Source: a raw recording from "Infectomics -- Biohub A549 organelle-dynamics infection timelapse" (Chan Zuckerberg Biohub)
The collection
Live A549 human lung adenocarcinoma cells carrying fluorescent reporters are imaged in 3D over time on Mantis, a combined label-free and light-sheet microscope, with or without flavivirus infection. For this marker there are 30 Zika virus fields (MOI 5, five wells) and 6 uninfected fields (one well, D6).

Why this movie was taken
It is one field of Zika-infected well C5, not chosen for what it shows; it may be uneventful. Left panel, fluorescence: green is G3BP1, a cytosolic protein that gathers in stress granules; magenta is pAL17, a viral infection reporter. The record does not describe how pAL17 works; from general knowledge, such sensors are anchored in the endoplasmic reticulum and move into the nucleus once cut by the viral protease. Right panel: label-free phase of the same field, one plane. 55 frames, 30 min apart, about 3 to 30 h after infection (taking the archive's stated time as the first frame); 0.227 µm per pixel. Fluorescence is a projection that may not span the cells' whole depth, shown with gamma 0.7; the brightest parts can saturate. Bleaching, drift and focus are uncorrected. Fields of one well can overlap.

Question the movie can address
Do the distributions of G3BP1 and the infection reporter, and the cells' appearance, change over this period, and if so when and in which cells?

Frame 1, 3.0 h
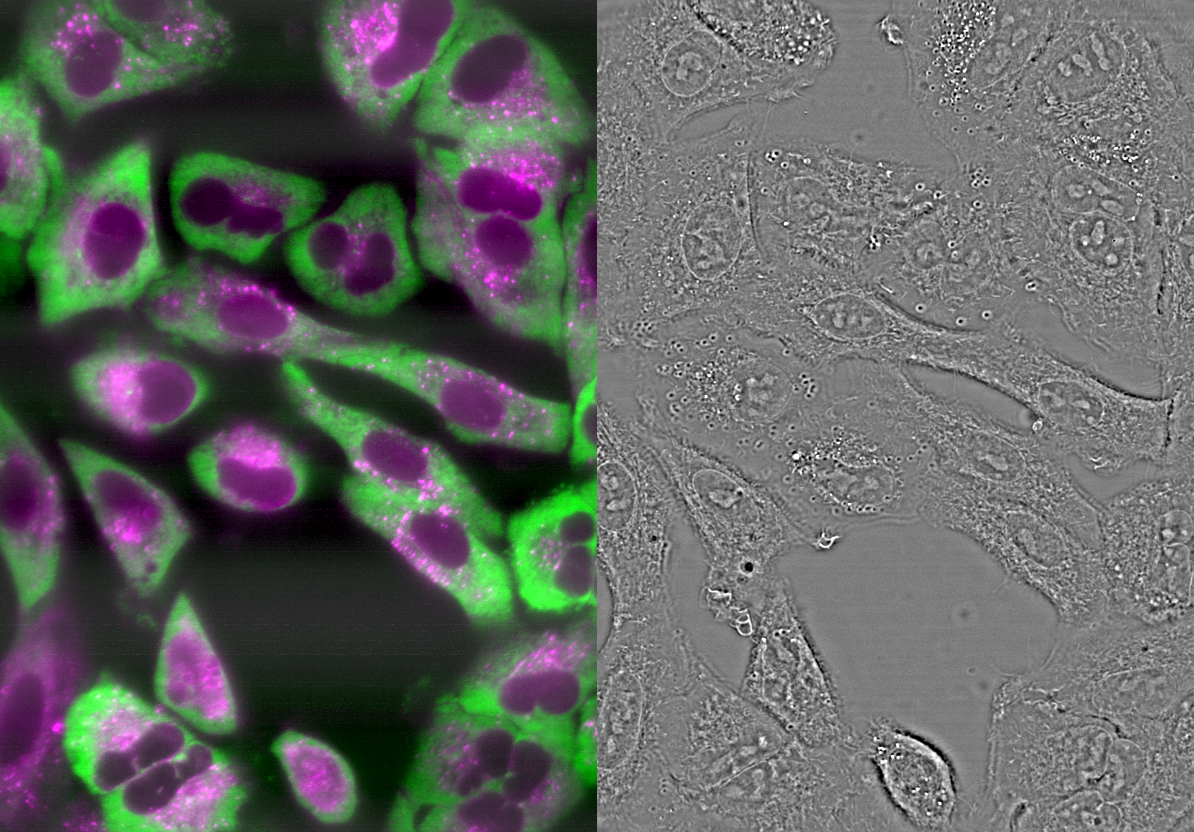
These A549 lung epithelial cells are three hours into Zika exposure and show no stress-granule response yet. G3BP1 is an RNA-binding protein that normally stays dispersed in the cytosol. When translation initiation stalls, for example after PKR senses double-stranded RNA, untranslated mRNAs accumulate and G3BP1 condenses with them into granules. In other studies Zika often restrains this assembly and uses G3BP1 for its own replication, so infection need not produce granules. Here G3BP1 fills the cytoplasm smoothly and is excluded from the nuclei, at levels that differ from cell to cell.

Zika copies its genome on remodelled ER membranes, where its protease also cuts the viral polyprotein. If pAL17 works like known sensors, that protease would release it to the nucleus. For now pAL17 is mostly perinuclear and in cytoplasmic puncta, perhaps ER plus vesicles or aggregates. Its weaker nuclear signal is a baseline, possibly partly from cytoplasm above or below in the projection, and not evidence of cleavage.

Most cells are spread and attached, with intact nuclei and clear nucleoli in phase; several have multiple or lobed nuclei, and one near the open gap is compact and refractile. At MOI 5 most cells have probably met virus, but at this stage entry and first translation would leave little visible trace.

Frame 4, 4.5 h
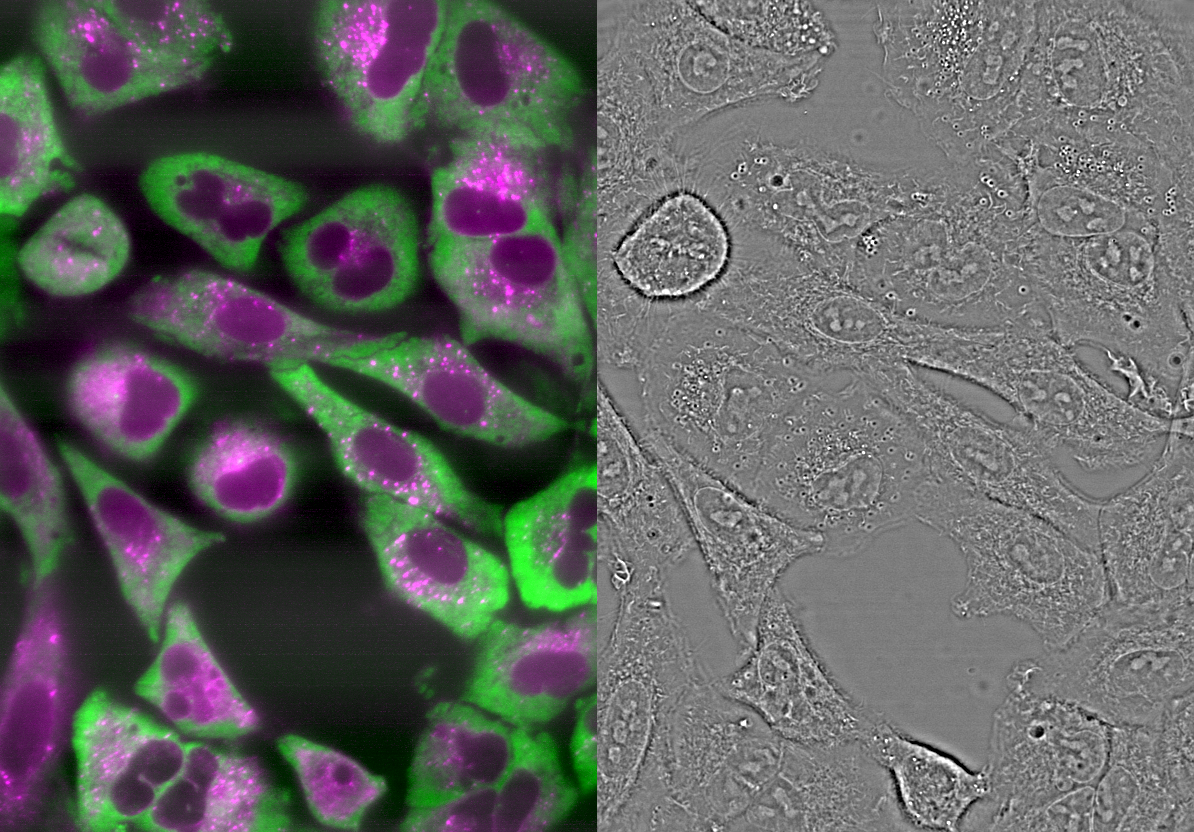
One cell at the upper left entered mitosis, so this cell was still cycling after virus exposure. At 4.0 h its nucleus still excluded G3BP1, but bright pAL17 foci lay against or over it, perhaps membrane gathered around separating centrosomes as the nucleus was indented in prophase. By 4.5 h the cell had rounded up, with a refractile edge in phase, and G3BP1 filled the former nuclear area except for a narrow central bar, probably chromosomes aligned at metaphase. Nuclear envelope breakdown explains both this G3BP1 spread and the loss of a distinct nuclear pAL17 pool; neither indicates a stress response or protease cleavage.

The compact cell by the open gap flattened and extended corners, so it is attaching and spreading rather than dying. Elsewhere G3BP1 stays diffuse, without granules, and pAL17 puncta rearrange around nuclei without a clear rise in nuclear signal. Viral protease activity is therefore not yet evident, though low activity could be missed.

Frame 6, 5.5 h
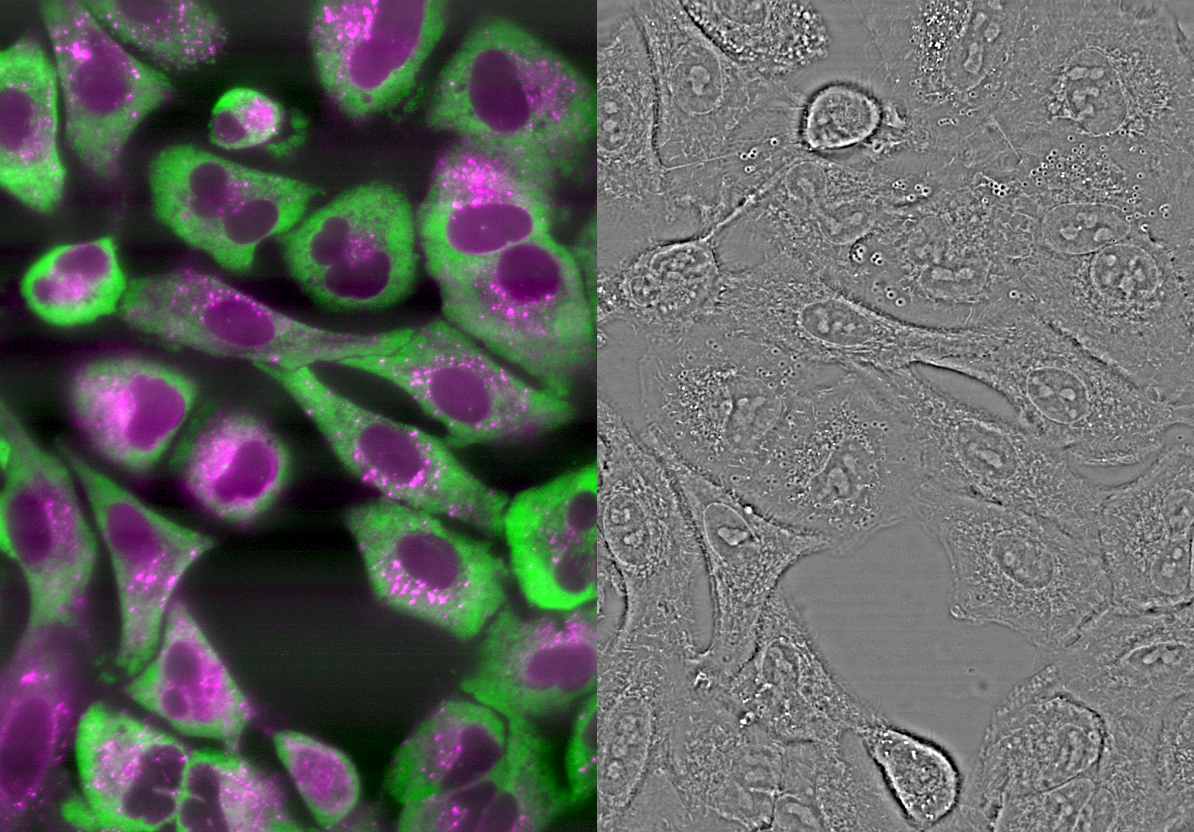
The cell that was in metaphase completed chromosome segregation and re-formed nuclei within half an hour, so virus exposure did not block its division. At 5.0 h two smaller daughters lay side by side, each with a nucleus excluding G3BP1 and holding pAL17. This restores normal compartments after envelope breakdown and gives no sign of protease cleavage. Their bright G3BP1 probably reflects thick, compact cytoplasm, and no granules appeared.

By 5.5 h the daughters had moved well apart. One is apparently the rounded cell now above its sister, and a thin strand visible in phase runs from the sister toward it, perhaps an unsevered intercellular bridge or a retraction fibre. The sister's nucleus has two lobes, so uneven nuclear reassembly may contribute to the lobed nuclei seen here.

The cell by the gap withdrew its corners into a refractile teardrop, so my reading of steady spreading was premature; its adhesion is changeable. Elsewhere G3BP1 stays diffuse. In the left member of two neighbouring pAL17-rich cells left of centre, nuclear pAL17 has crept up by about half since 3.0 h while its neighbour's is nearly unchanged, a possible first hint of cleavage but still small.

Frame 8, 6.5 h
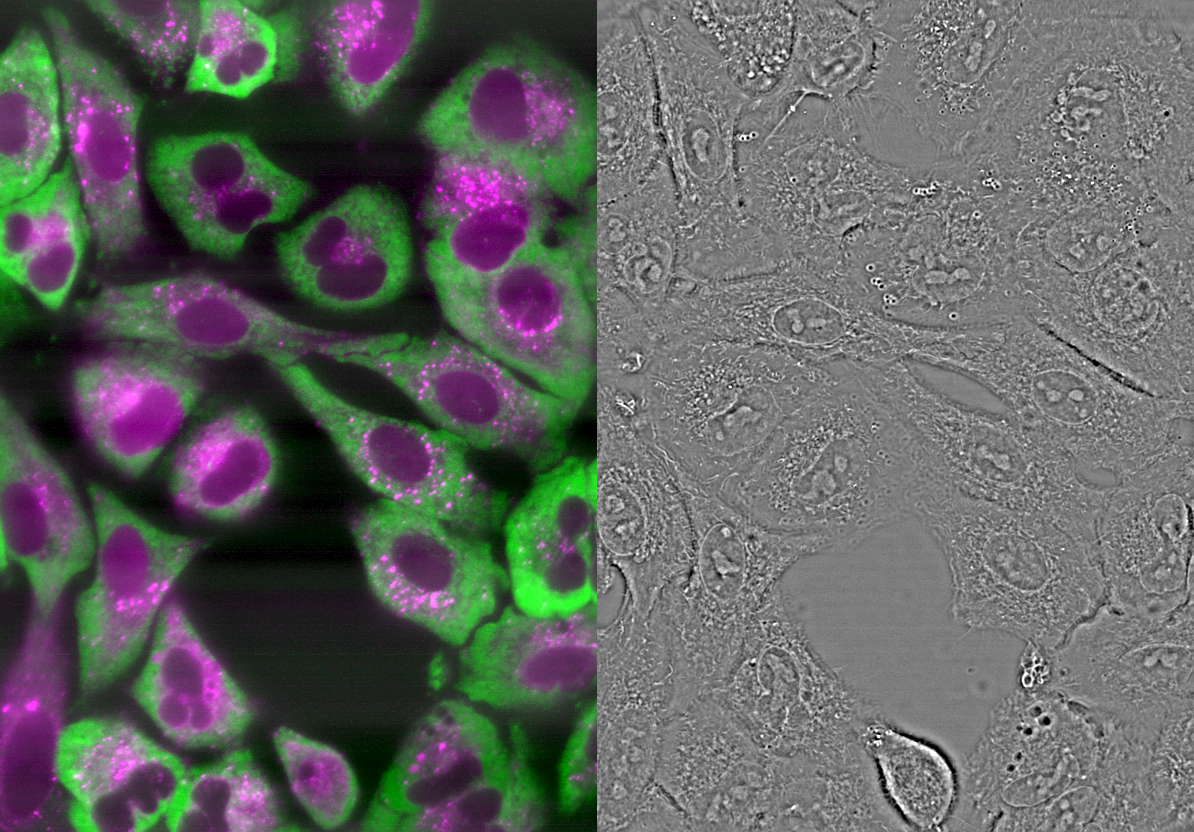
Both daughters of the earlier division are returning to interphase form. They flatten until their refractile edges fade, and G3BP1 stays diffuse outside nuclei that now appear as two or more lobes or separate bodies in each. Uneven chromosome segregation or nuclear reassembly could produce this, independently of infection. The strand between them thins, and by 6.5 h only a short segment remains beside the upper daughter, so the link has probably broken or retracted; this does not settle whether it was an intercellular bridge.

A cell beside the gap at lower right formed large round vacuoles that exclude G3BP1, two at 6.0 h and more by 6.5 h. A vesicular cluster containing G3BP1 also appeared at its margin, probably blebbed cytoplasm. Macropinocytosis or local stress could explain this; one cell cannot tie it to Zika.

The left member of the two neighbouring pAL17-rich cells left of centre is building a nuclear pAL17 pool: it has about doubled since 3.0 h, while G3BP1 over the same nucleus fell and the neighbour's nuclear pAL17 stayed level. Overlying cytoplasm or a focus change would not do that, so early protease cleavage is now the likelier reading there. No cell shows stress granules.

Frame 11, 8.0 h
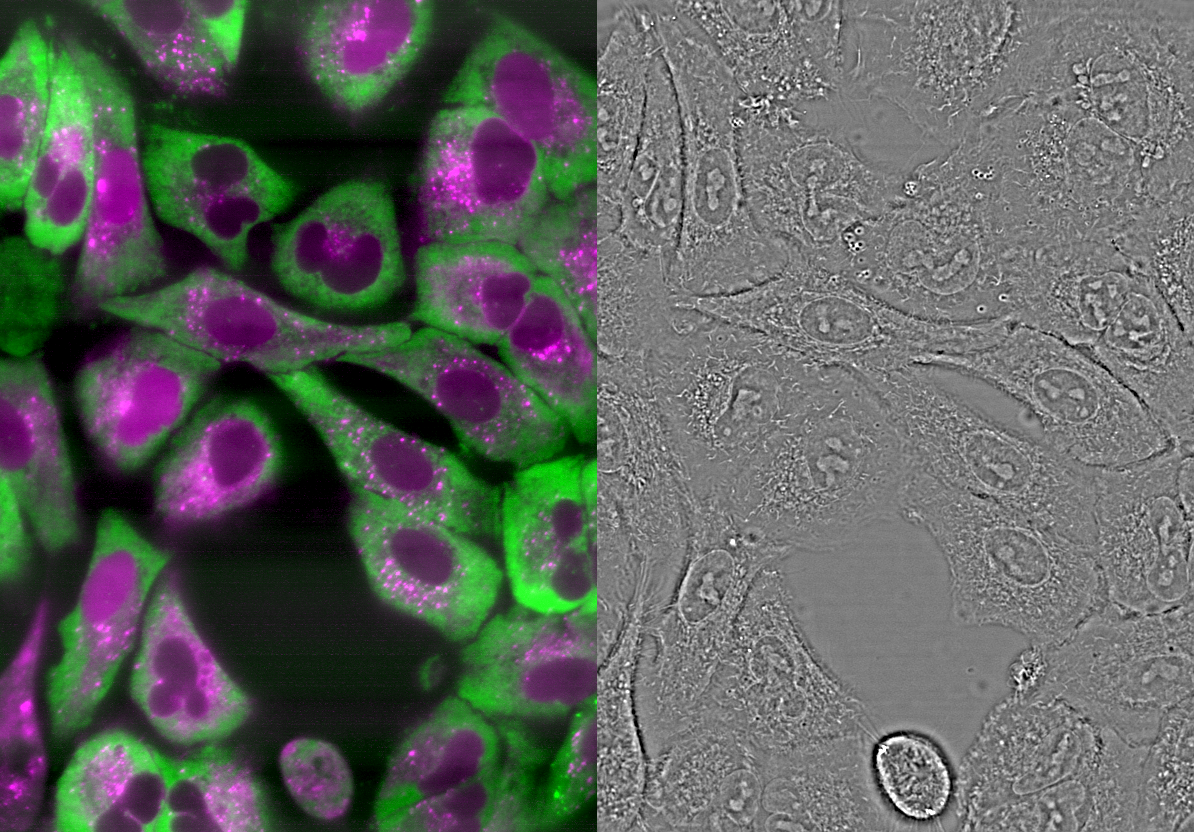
A second cell, at the upper right, divided, so cycling continues in at least part of this virus-exposed population. By 7.0 h it had rounded and G3BP1 had entered the former nuclear area around dark central material, probably condensed chromosomes. Two daughters were present at 7.5 h, and by 8.0 h they had flattened with their G3BP1-excluding nuclei close together.

Nuclear pAL17 has roughly doubled in a few non-dividing cells: the elongated upper-left cell, the left member of the pair left of centre, and a spindle-shaped cell at lower left. In the first two, G3BP1 over the nucleus fell meanwhile, so overlapping cytoplasm is not the cause and early protease cleavage is plausible; the pair's other nucleus has not followed.

The vacuoles beside the gap had gone by 7.0 h, favouring transient swelling or macropinocytosis over progressive damage. The teardrop cell lost its extensions and rounded by 8.0 h; mitosis or detachment remain possible.

The first G3BP1 condensation is brief and at the field's edge. A cell cut off by the right edge held about ten G3BP1 foci at 7.0 h, few at 7.5 h and none at 8.0 h, when foci appeared instead in another cut-off cell at the lower right edge. Such quick dissolution suggests a mild or self-limited stress. G3BP1 stays diffuse in the other cells.

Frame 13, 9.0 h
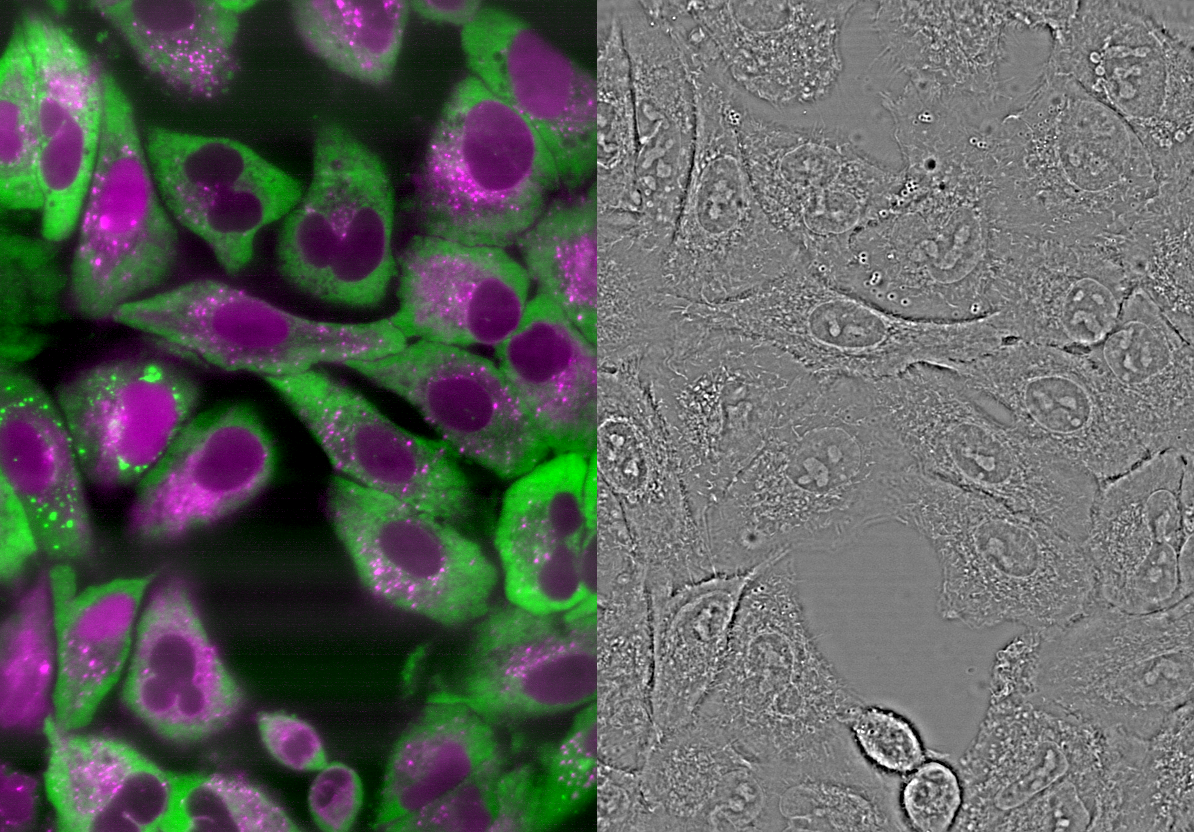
Two neighbouring cells at the left switched on a stress-granule-like response within half an hour. In both, G3BP1 was diffuse at 8.0 h and had condensed by 8.5 h as the surrounding cytosolic signal fell. The left member of the pAL17-rich pair formed large perinuclear bodies plus small foci; the cell at the left edge formed scattered puncta, which were fewer and larger by 9.0 h, consistent with fusion or growth of condensates. A plausible trigger is viral double-stranded RNA activating PKR, which the movie does not show. In other A549 work, Zika-induced eIF2α phosphorylation did need PKR but was detected only after 12 h and without translation arrest (PMC10653888), so this response is early, and G3BP1 foci alone do not prove stalled translation.

The pair member's nuclear pAL17 was already raised, supporting active infection there. However, the edge cell's nucleus is dimmer, and the upper-left and spindle-shaped cells have bright nuclear pAL17 without granules, so the two signals are not tightly coupled.

The rounded teardrop cell was in mitosis, not detaching: it split into two daughters by 8.5 h, which have G3BP1-excluding nuclei by 9.0 h, and one is elongating. A top-edge cell also rounded on retraction fibres at 8.5 h and had re-spread by 9.0 h, probably another mitosis. Most other cells keep G3BP1 diffuse.

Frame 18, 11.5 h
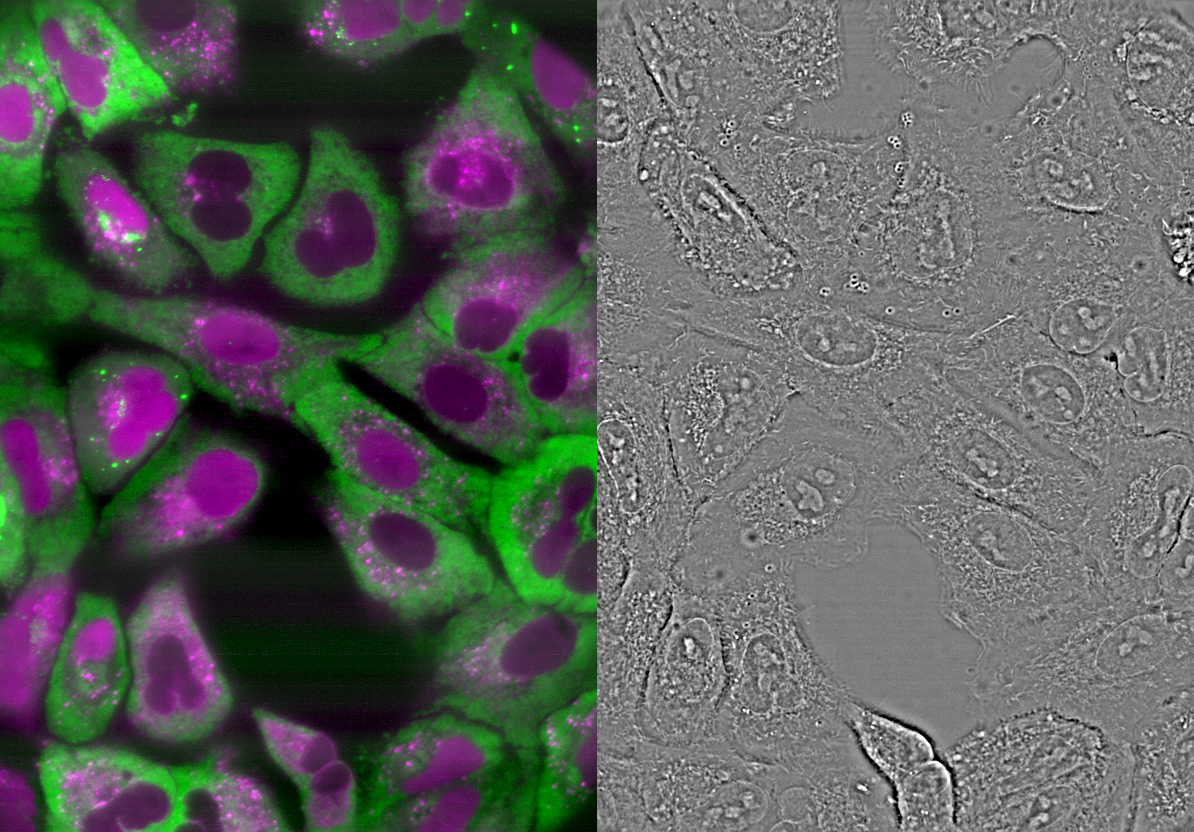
The stress-granule-like response spreads, but it is also reversible. In the left-edge cell, G3BP1 foci persist through 10.5 h and disperse by 11.0 h, suggesting that translation at least partly resumed. The pair member loses its large bodies by 9.5 h yet keeps small foci. The upper-left cell condenses G3BP1 at 11.0 h and builds larger perinuclear bodies by 11.5 h, while its edges retract. Foci also appear along the top from 9.5–10.0 h, within about 1.5 h of the top-edge cell's probable mitosis, so having just divided does not keep a cell out of this response.

The upper-left nucleus was rich in pAL17 hours before its granules formed, so my weak-coupling reading may partly reflect a delay: protease activity first, stress later. The pair's right member now supports cleavage more strongly: its nuclear pAL17 roughly doubles between 9.0 and 11.5 h while its perinuclear pool fades, without granules. The edge cell's nucleus brightens too.

A cell at the right edge breaks into refractile blebs by 10.5 h, probably apoptosis, though its infection status is unclear. The teardrop cell's daughters stay compact until 11.0 h, then begin to elongate and spread.

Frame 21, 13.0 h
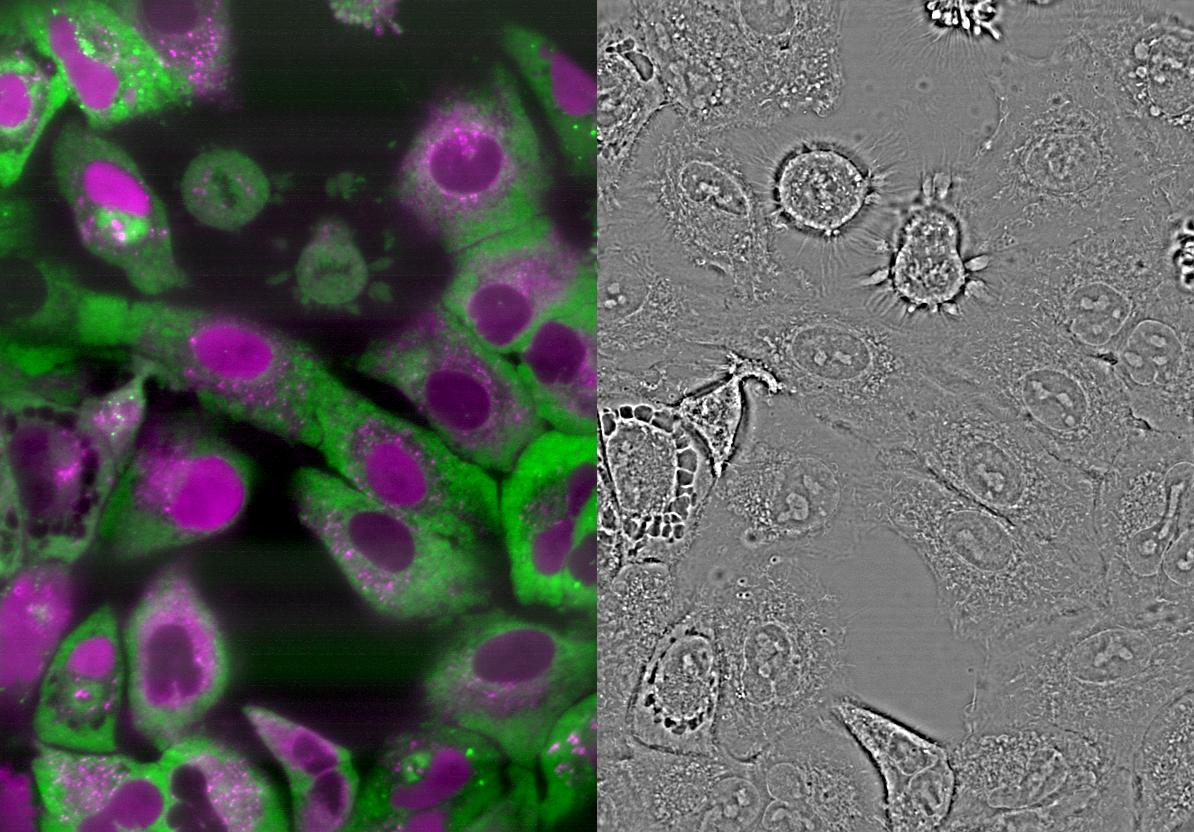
Some protease-positive cells are now failing. The pair member that kept small G3BP1 foci rounded and blebbed abruptly by 12.5 h, then collapsed into an angular remnant still holding foci by 13.0 h, probably dying. Its left-edge neighbour developed peripheral vacuoles at 12.5 h, which ringed the whole cell by 13.0 h as nuclear pAL17 faded, perhaps through leakage or degradation. Its earlier granule dispersal therefore need not have meant recovery, as I suggested. The spindle-shaped cell, also rich in nuclear pAL17, is vacuolating too. Zika causes ER-derived vacuolation in other cells, but these vacuoles' origin is unknown here. A top-edge cell shrank into refractile blebs by 12.5 h.

Two neighbours with weak nuclear pAL17 instead entered mitosis, rounding with G3BP1 around narrow central bars, probably chromosomes, by 13.0 h.

The stress-granule-like response persists in the upper-left cell's large perinuclear bodies, while foci multiply in a top-left cell and appear in one at lower right.

